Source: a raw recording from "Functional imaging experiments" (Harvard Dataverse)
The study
Two-photon imaging of one mushroom body output neuron type (MBON03, MBON04 or MBON22) in 27 tethered flies, single- or group-housed, over five 5-minute trials each. Some flies were never given a second fly.

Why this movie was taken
One recording of many, not chosen for what it shows. The adult female Drosophila is head-fixed on an air-supported ball, single-housed and never given a second fly (inferred from the label "iso-alone"). This is epoch 2 of 5 (file label "before"), about 7 min after epoch 1 began; epoch 1 is this fly's control. No timed stimulus; walking is not shown. Neurites of MBON03 (MBON-beta'2mp) express both markers. Three panels, same field: top, green, GCaMP6s (calcium); middle, GCaMP6s dF/F, black (0 or less) to pale yellow (1.5 or more), F0 being each pixel's 20th percentile, dim pixels damped; bottom, magenta, tdTomato (structural, calcium-insensitive). Single plane, 0.311 µm/pixel, orientation unknown. 300 frames, 1.00 s apart, each the mean of 8 raw frames; aligned on tdTomato and smoothed, with edges filled by reflection. Drift, deformation and bleaching are uncorrected, so changes shared with tdTomato may not be calcium. The authors excluded the first minute because of possible scan-onset effects.

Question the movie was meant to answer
Does calcium in MBON03 neurites change over five minutes in a fly that is alone, when and where, and is any change absent from tdTomato?

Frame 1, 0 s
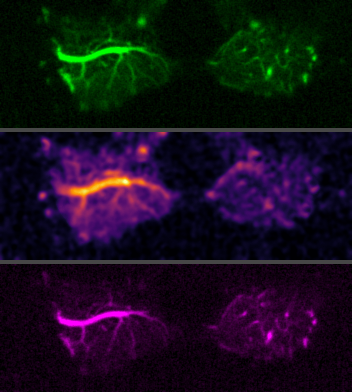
MBON03 is a mushroom body output neuron that reads out the β'2mp compartment of the medial lobe. In other work, its dendrites collect input from α'/β' Kenyon cells, local dopamine neurons tune those synapses, and the glutamatergic output neurons of its group drive avoidance and wakefulness when activated [PMC4273436]. Here GCaMP6s reports the calcium that enters as the neuron is driven, while tdTomato reports only where its membrane and cytoplasm lie. With no second fly and no timed stimulus, any fluctuation should reflect internal state, self-motion or ongoing input, giving a baseline for socially evoked activity.

The two arbors flanking a dark gap are probably two different cells. Each hemisphere has a single MBON03, whose dendrites lie in the lobe opposite its cell body [PMC4273437]. One arbor has a thick trunk lying in the plane with fine branches fanning from it; the other is cut mostly as thin processes and puncta, so the plane samples them unequally.

Calcium is already high, with trunk dF/F near 1.2. The fine branches and the opposite arbor look modest partly because the dF/F calculation damps dim pixels: their GCaMP6s is also well above its own low level. All five recordings of this fly start high, so scan onset probably contributes, and whether this is spontaneous activity remains open.

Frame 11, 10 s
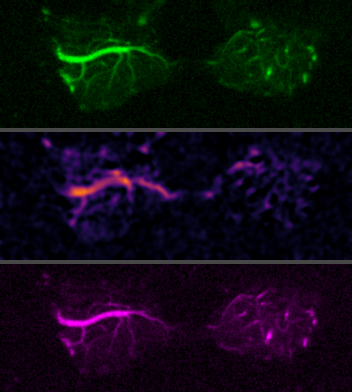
MBON03's calcium peaks within the first three seconds and then ebbs. Trunk dF/F reaches the top of the display range at 1 to 3 s, then falls to less than half of that by 10 s. The diffuse signal of the fine arbor fades earlier, halving by about 5 s against about 10 s for the trunk, and the opposite arbor declines over the same seconds. tdTomato falls too, by about a tenth in the trunk and a quarter in the fine arbor, so part of the decline is bleaching or focus; GCaMP6s falls clearly more, so most of it is probably calcium.

A fall over several seconds outlasts the GCaMP6s decay expected after a brief burst, suggesting that drive to the neuron is waning gradually. The trunk may hold calcium longer because a thick neurite has less membrane per volume for pumping it out. The joint decline suggests shared input or state, but settling after scan onset would look similar.

Some fine detail is movement: a looped side branch and short processes in the opposite arbor sharpen in both markers, as if the plane shifted slightly. A faint process now seen between the arbors probably crosses the midline.

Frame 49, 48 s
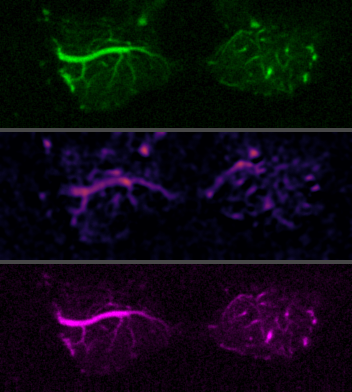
MBON03 is not simply settling from its opening high: its calcium wanes and then rises twice with no timed stimulus. Trunk dF/F sinks to a low near 21 to 22 s, reaches about 0.85 at 27 to 28 s, dips by 32 s, is high again from 36 to 42 s and has halved by 48 s. Trunk tdTomato wavers by up to a quarter during brief plane shifts at 25 and 35 s, but the rises persist after it recovers, so they are mostly calcium. Their return weakens scan onset as the sole explanation and favours fluctuating Kenyon cell drive or internal state. Because each plane shift falls at the start of a rise, a body movement or arousal change may accompany the drive.

Both arbors join each rise, but they end it differently. The opposite arbor brightens with the fine branches at 24 to 26 s, even allowing for movement that gives it bright spots beside dark holes. By 29 s it is almost quiet while the trunk is still high and the fine branches are only starting to fade. By 42 s it again carries a diffuse rise. If the arbors are the left and right MBON03, the two cells share drive but may lose it at slightly different times.

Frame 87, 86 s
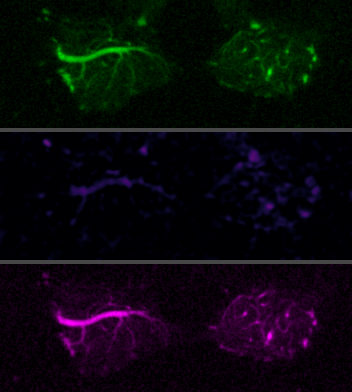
MBON03 goes through two full calcium bouts, almost entirely after the first minute, so scan onset is an unlikely cause. Both arbors are near baseline from 54 to 58 s. The first bout starts at 59 s, lifts trunk dF/F to about 0.9 from 63 to 67 s and fades by about 72 s. The second starts abruptly at 73 s, when fine branches, trunk and opposite arbor all gain calcium relative to tdTomato, peaks at 74 to 76 s and is over by 85 s. Between 63 and 69 s trunk tdTomato barely changes while GCaMP6s rises and falls, so this is clearly calcium. Drive is probably arriving in bouts lasting several seconds, from Kenyon cells or a change in behavioural state.

Each bout opens with a brief plane shift, at 59 to 60 s and at 73 s, which produces hot spots and dark holes on top of the real rise. Body movement and drive may therefore start together.

The opposite arbor joins both bouts but peaks near 62 s in the first and is silent by 67 s, when the trunk is still high; it begins to fall while the fine branches are still climbing. In the second it outlasts the fine branches. That supports partly separate drive to the two sides.

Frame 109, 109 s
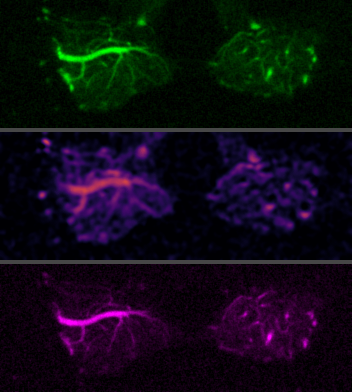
MBON03 fires a brief calcium bout, falls silent, then builds a larger, longer one. Trunk dF/F reaches only about 0.3 at 90 s and is back near its 86 s level by 93 s, a decline fast enough to be mostly GCaMP6s decay after a short burst. After a faint ripple near 96 s, both arbors are near baseline from 98 to 100 s.

The next bout enters the thin neurites first. Calcium is faint at 102 s; at 103 s a diffuse signal fills the fine arbor and the opposite arbor while the trunk is hardly raised, and the trunk follows over the next two seconds, reaching about 0.7 at 109 s. Fine-arbor GCaMP6s rises by about half while its tdTomato gains about a tenth, so this is mostly calcium, and the delay also holds when trunk GCaMP6s is judged against trunk tdTomato. That order fits Kenyon cell input arriving on thin dendrites and a thick trunk that loads more slowly. The fine arbor dips near 107 s and refills by 109 s, suggesting repeated rather than steady input.

The opposite arbor shares the 90 s bout, the silence and the return, though more weakly, which favours a common drive. Its bright puncta beside dark holes at 109 s probably include movement.

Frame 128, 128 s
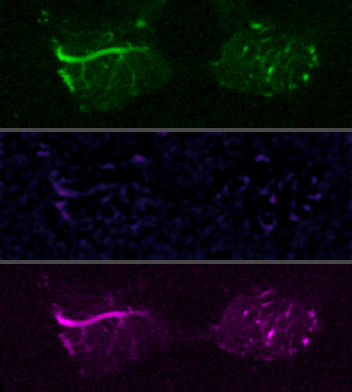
MBON03 sustains its bout for about ten seconds and then shuts down, first in the fine processes and last in the trunk. Trunk dF/F holds at about 0.55 to 0.75 through 119 s, which outlasts GCaMP6s decay after one short burst and suggests that input, probably from Kenyon cells, kept arriving. The fine branches brighten again from 117 to 121 s, probably a late pulse of that input.

Between 121 and 123 s the fine signal and the opposite arbor lose most of their calcium, while the trunk drops only by about a fifth. The trunk then falls to about 0.3 by 125 s and nears baseline by 128 s, fast enough to be mostly indicator decay once drive stops. This order again fits slower loading and clearance in the thick neurite, though trunk spiking outlasting dendritic input is possible. Trunk tdTomato dims by about 14% between 122 and 128 s, which exaggerates the final drop, but most of the collapse is calcium.

The remaining signal at 128 s, along trunk edges and opposite puncta, is probably movement, since tdTomato shows the processes shifting too.

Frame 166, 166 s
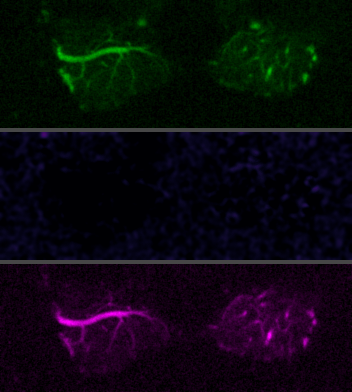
MBON03 enters its longest quiet stretch so far, opened by one weak event. At 131 s the fine branches, the opposite arbor and the trunk all gain a little calcium relative to tdTomato, by about a fifth at most, and lose it over the next five or six seconds. In dF/F the trunk seems left out only because the plane has shifted off it: its tdTomato is down by about a fifth, while tdTomato in the fine arbor and at the trunk's outer end rises. The broad diffuse rise is therefore part movement and part a small calcium entry, probably from a weak or brief Kenyon cell input, and the intense spots at the trunk's outer end are mostly movement.

By 141 s the plane has returned and only a faint trace lies along the trunk. The thin extension toward the midline at 147 s is probably mostly plane shift, since tdTomato reveals it too.

From 153 s the trunk and fine arbor sit at or below their own low reference, with only scattered puncta opposite, and by 166 s both sides are nearly silent. Trunk tdTomato persists, so MBON03 has not left the plane; its drive has probably dropped, although GCaMP6s bleaching could deepen the apparent low.

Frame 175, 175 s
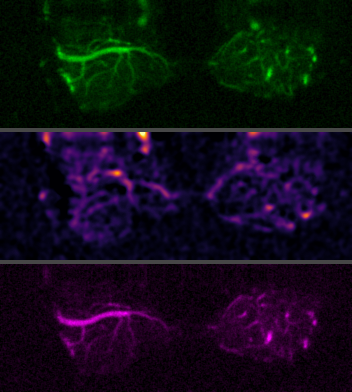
MBON03 stays nearly silent through 173 s, then takes up calcium from 174 s. The quiet is broken at 168 to 170 s by a plane shift, not firing: the trunk dims to about half in both markers, while tdTomato reveals a straight process in the opposite arbor and a continuous thin neurite joining the two sides, supporting a midline crossing. Both arbors are quiet again at 171 s, so this jolt, perhaps a body movement, was not followed at once by a calcium rise.

At 175 s the fine branches and the opposite arbor rise together, the fine branches most. The trunk still looks dark in dF/F, but only because it had sunk below its low reference and the plane has moved slightly off it again; relative to tdTomato it is already climbing, though it has covered less of its course than the branches. The tdTomato in the fine arbor does not brighten, so the diffuse part is calcium, probably Kenyon cell input reaching thin dendrites and loading the trunk about a second later. The brightest line beside the trunk and the neurites toward the midline are partly movement, because tdTomato also reveals them.

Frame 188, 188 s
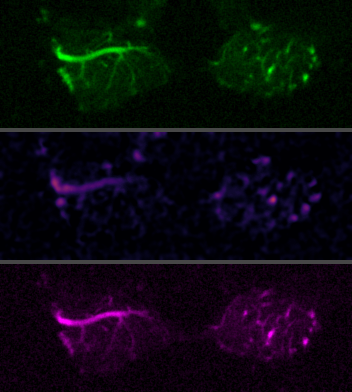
MBON03 fires one of its strongest bouts so far, so the rise at 175 s was its leading edge rather than an isolated weak input. Within about three seconds the trunk goes from its low reference to dF/F near 1, faster than the build before 109 s, and it peaks near 1.3 at 182 s. The fine branches are full by 176 s, about a second before the trunk, consistent with Kenyon cell input entering thin dendrites first. Trunk tdTomato also rises by about a quarter and falls back as the plane shifts, so the trunk's swing is exaggerated, but relative to tdTomato its calcium still rises strongly and holds from 177 to 184 s, which implies sustained input.

The bout then winds down over about six seconds. The fine arbor holds its diffuse signal through 184 s and is nearly silent by 188 s, while the trunk still keeps a fading trace, again fitting slower clearance there. The opposite arbor shares the timing; it is weaker, though less so than dF/F suggests, because dim processes are damped.

The hottest spots beside the trunk and the bright midline neurites are partly plane shift, since they recede in tdTomato too by 184 s. That shift overlaps the start of the bout, so a body movement or arousal change may accompany the drive, but walking is not shown.

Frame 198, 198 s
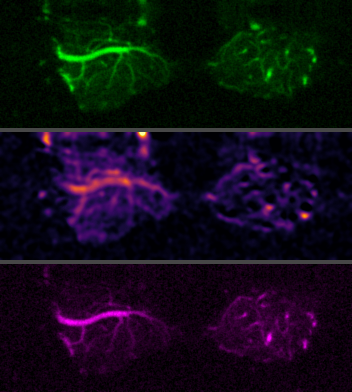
MBON03 fires twice in quick succession. The first bout is brief: between 188 and 190 s, trunk, fine branches and opposite arbor rise together, the trunk to dF/F near 0.6. Trunk tdTomato climbs by about 16% over the same two seconds, so the trunk's rise is partly plane shift; the fine arbor brightens without a tdTomato gain, making it the better evidence for calcium. Most of the fine-arbor rise is complete at 189 s, when the trunk, relative to tdTomato, has hardly moved, so the branches again lead by about a second. The fine signal fades by 195 s, and the trunk declines with it, fitting indicator decay after a short burst of input.

By 196 s calcium jumps again and climbs further by 198 s, suggesting renewed drive, probably from Kenyon cells. This second rise coincides with a plane shift: tdTomato also reveals sharper side branches, and the opposite arbor shows bright outlines beside dark holes. Its diffuse part and the trunk's gain are probably calcium, because trunk tdTomato changes by less than a tenth. Body movement may accompany the drive here.

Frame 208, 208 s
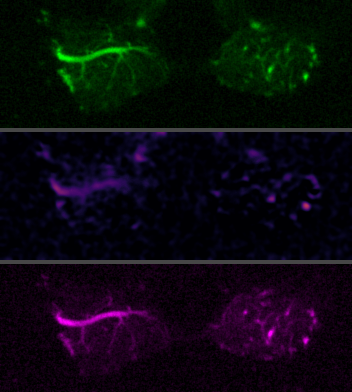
MBON03 sustains its second bout for several seconds and then shuts down. The plane shift seen at 198 s eases by 200 s, yet calcium stays high: the fine branches fill with diffuse signal and the opposite arbor shows a weaker, even rise without its earlier dark holes. That supports real calcium entry on both sides, so the 196 s jump was not only movement. Trunk dF/F reaches about 1 from 201 to 203 s, suggesting continued drive, probably from Kenyon cells.

Between 203 and 205 s the fine signal drops sharply and the opposite arbor falls to scattered puncta, while the trunk lags about a second behind, fades gradually and is still weakly raised at 208 s. Trunk tdTomato declines by about 14% over these seconds, so part of the trunk's fall is plane shift, but most is calcium clearing and indicator decay once drive stops. The residue looks strongest at the trunk's outer end, where tdTomato is also higher than at 198 s, so that hot spot is probably mostly plane shift rather than local spiking.

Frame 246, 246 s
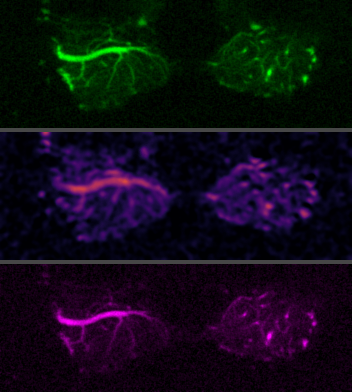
MBON03 falls silent, fires a weak bout, and is then active in two longer ones. Both arbors are near baseline at 210 to 214 s. From 215 to 219 s a diffuse signal fills the fine branches and the opposite arbor, with the trunk following to dF/F of about 0.4, and by 221 s it is fading. A stronger bout starts at 224 s. Trunk dF/F is about 0.6 to 0.7 from 226 to 230 s and then looks lower, but trunk tdTomato falls with it; relative to tdTomato the trunk holds a plateau until 237 s, and both arbors stay filled, suggesting continuing input, probably from Kenyon cells.

Between 237 and 240 s drive lapses: the fine branches and the opposite arbor lose most of their signal while the trunk keeps more of its own, again fitting slower clearance there. Calcium rebuilds from 241 s and both sides are high at 246 s, favouring a shared drive.

The 227 and 246 s states overlap plane shifts that sharpen fine processes and the opposite arbor's outline in tdTomato, so the bright lines there are partly movement. The diffuse fine arbor does not brighten in tdTomato, so the broad rises are mostly calcium.

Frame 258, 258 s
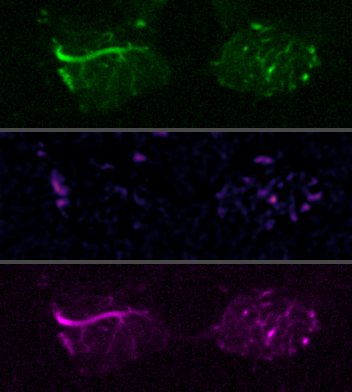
MBON03 keeps its bout going to about 256 s, with only a slight lull near 250 s, and then falls silent. Trunk dF/F appears to halve by 250 s, but the plane shifts off the trunk and its tdTomato dims by about an eighth; relative to tdTomato its calcium barely drops. The fine branches weaken modestly, then refill at 252 s as trunk dF/F returns to about 0.8. Input, probably from Kenyon cells, therefore eased briefly and was renewed before the previous calcium had cleared.

The end is real but also distorted. At 257 s the trunk goes dark in dF/F because its tdTomato has fallen by a fifth or more; relative to tdTomato it is still raised while the fine branches have almost emptied, and it clears only over the next two seconds. The branch-first order of earlier bouts holds, again fitting slower clearance in the thick neurite.

The opposite arbor is weaker at 252 s than at 248 s, when the fine branches are stronger, and recovers by 255 s. Its overall tdTomato is unchanged, so a small difference in drive between the two sides is possible, though movement also alters which of its processes are in the plane. The outer-end hot spot returns with the shifted plane, supporting movement as its cause.

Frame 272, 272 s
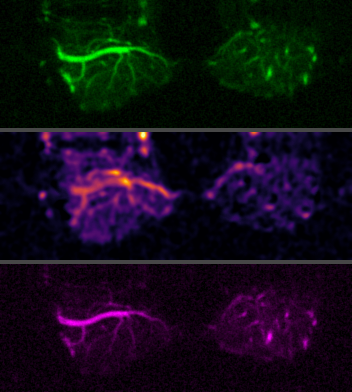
MBON03 stays silent for about 12 seconds, then fires abruptly, repeating the quiet-then-bout pattern seen before 181 s. From 258 to 270 s trunk dF/F is at its low reference. The plane has shifted, leaving trunk tdTomato 10 to 30% low, but calcium is low relative to tdTomato as well, so the silence is real. Residual spots at the trunk's outer end and in the opposite arbor come and go without a broad rise, so they are probably plane shift.

Between 270 and 272 s calcium enters much of the neuron. At 271 s the fine branches and the opposite arbor have already covered more than half of their rise and the trunk about a third; by 272 s trunk dF/F is about 0.7 and the fine branches are full. Thin neurites thus lead by roughly half a second, as expected if shared input, probably from Kenyon cells, lands on thin dendrites first.

The plane also moves back onto the trunk: its tdTomato rises by about a quarter, exaggerating its jump, and reveals its extension toward the midline, sharper side branches and the opposite arbor's curved edge. The diffuse fine arbor does not brighten in tdTomato beyond a few percent, making it the best evidence for calcium. A body movement may accompany this bout too, but walking is not shown.

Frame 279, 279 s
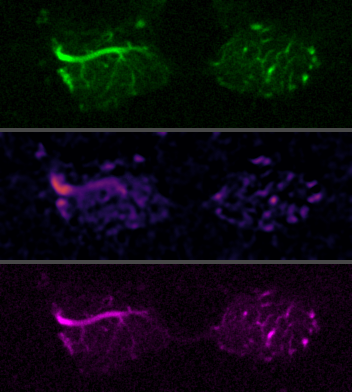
MBON03 sustains this bout for about six seconds and then lets its calcium fall. The hot lines toward the midline and above the trunk fade by 274 to 275 s as the plane shift eases, yet the trunk stays near dF/F 0.75 to 0.9 and the fine branches remain diffusely filled. This supports real calcium entry at 272 s, with continued drive, probably from Kenyon cells, because the plateau outlasts one short burst.

The trunk's apparent drop to about half at 277 s is not calcium: its tdTomato dims by the same step as the plane moves, the thin neurite joining the two sides reappears, and relative to tdTomato the trunk is unchanged. Its hot outer end brightens in tdTomato and is again movement. The real decline comes over the next two seconds, when the fine branches and the opposite arbor lose about half their signal by 279 s and the trunk only about a quarter. The branch-first order therefore holds here too, and drive has eased on both sides. The opposite arbor's even signal at 274 s breaks into puncta that partly track the shift.

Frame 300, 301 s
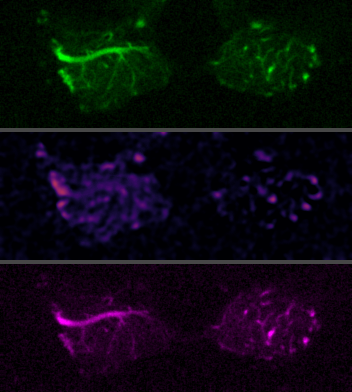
MBON03 fires one more strong bout, falls silent, and fires again as the recording ends. The calcium that eased at 279 s rebuilds, and by 284 s trunk dF/F is about 0.65, the fine branches are filled, and the opposite arbor shows a weaker, even rise, so drive has returned, probably from Kenyon cells. Calcium declines from 286 s and is mostly gone by 290 s. Trunk tdTomato dims by about a fifth, exaggerating the trunk's fall, but its partial recovery at 294 s with dF/F still near baseline confirms a real silence.

From 297 s the fine branches and opposite arbor rise without matching tdTomato brightening. The trunk looks only weakly raised, but the plane has again shifted off it; relative to tdTomato it follows a second or so later and by 300 s is about as high as in several earlier bouts. The fine branches and opposite arbor are already falling at 301 s, so the film catches a short bout past its peak in the thin neurites. The outer-end hot spot at 287, 290 and 301 s again tracks the shifted plane.

Across five minutes, this solitary fly's MBON03 cycles between silence and bouts lasting seconds. Broad rises absent from tdTomato are best explained by calcium, and bouts this strong so late argue against bleaching dominating. Their trigger remains unknown.

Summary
MBON03 reads out the mushroom body's β'2mp compartment. In other work, Kenyon cells drive its dendrites, dopamine tunes those synapses, and its group of glutamatergic output neurons promotes avoidance and wakefulness [PMC4273436]. Each hemisphere has one MBON03 [PMC4273437], so the two arbors are probably two cells. In this solitary fly, their calcium alternates between near-silence and bouts lasting from a few seconds to more than twenty.

Calcium is highest in the first 3 s, partly a scan-onset effect, since all five recordings of this fly start high. It ebbs to about 22 s, then rises at 24-31 and 33-50 s. Later bouts occupy about 59-71, 73-83, 89-92, 101-126, 174-187, 189-194, 196-209, 215-222, 224-239, 241-258, 271-279 and 280-290 s, with a weak event at 131 s and a last bout from 297 s that is already fading in the thin neurites at the end. The main quiet stretches are about 141-173 and 258-270 s.

In the better-sampled arbor, trunk dF/F usually reaches 0.6 to 1. The fine branches and the opposite arbor look weaker partly because dim pixels are damped. Drive probably comes from Kenyon cells, but no input was recorded.

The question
Yes, within the limits of one plane. Calcium changes repeatedly in this lone fly, in trunk, fine branches and opposite arbor. The cleanest cases are the trunk between 63 and 69 s, where GCaMP6s rises and falls while tdTomato barely changes, and the fine arbor between 173 and 176 s, where GCaMP6s climbs steeply without a tdTomato gain. Bouts recur long after the first minute, so scan onset is not their main cause.

Trunk tdTomato is not steady: it swings by 10 to 30% with plane shifts, halves at 169 s, and is lower late in the recording. Several apparent trunk falls (250, 257, 277 s) are partly or wholly these shifts, and the late bouts are larger than trunk dF/F shows. Trunk-end hot spots, opposite puncta and midline lines also track movement. The trigger, spikes and any social effect cannot be judged from this recording.

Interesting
Thin neurites lead and the trunk lags. Judged against tdTomato, the fine branches rise about half a second before the trunk in 13 of 15 onsets and fall before it in 14 of 16 declines, with side branches in between. This could mean input on thin dendrites followed by slower loading and clearance in the thick neurite. Confidence is moderate to high for the order, which recurs in this fly's two neighbouring recordings, and moderate for the cause. Faster volumetric imaging with voltage recording would separate clearance from continued spiking.

The two arbors share nearly all bouts (correlation about 0.9 between fine branches and opposite arbor after the first minute), but the opposite one sometimes ends early (28-29, 64-67 s) or late (77-80 s). This could mean common drive to two cells with local differences. Confidence is high for sharing and low to moderate for divergence, since the plane samples them unequally. Volumetric imaging of both sides while silencing Kenyon cells on one side would test it.

Many bouts open with the same brief plane shift (25, 35, 59, 73, 100, 175, 198, 216, 272 s), far more often than expected by chance, so self-motion or arousal may accompany the drive. Confidence is moderate: the 190 and 284 s bouts lack it, and shifts at 147 and 169 s had no bout at once. Comparing ball rotation with movement-corrected calcium would test this.

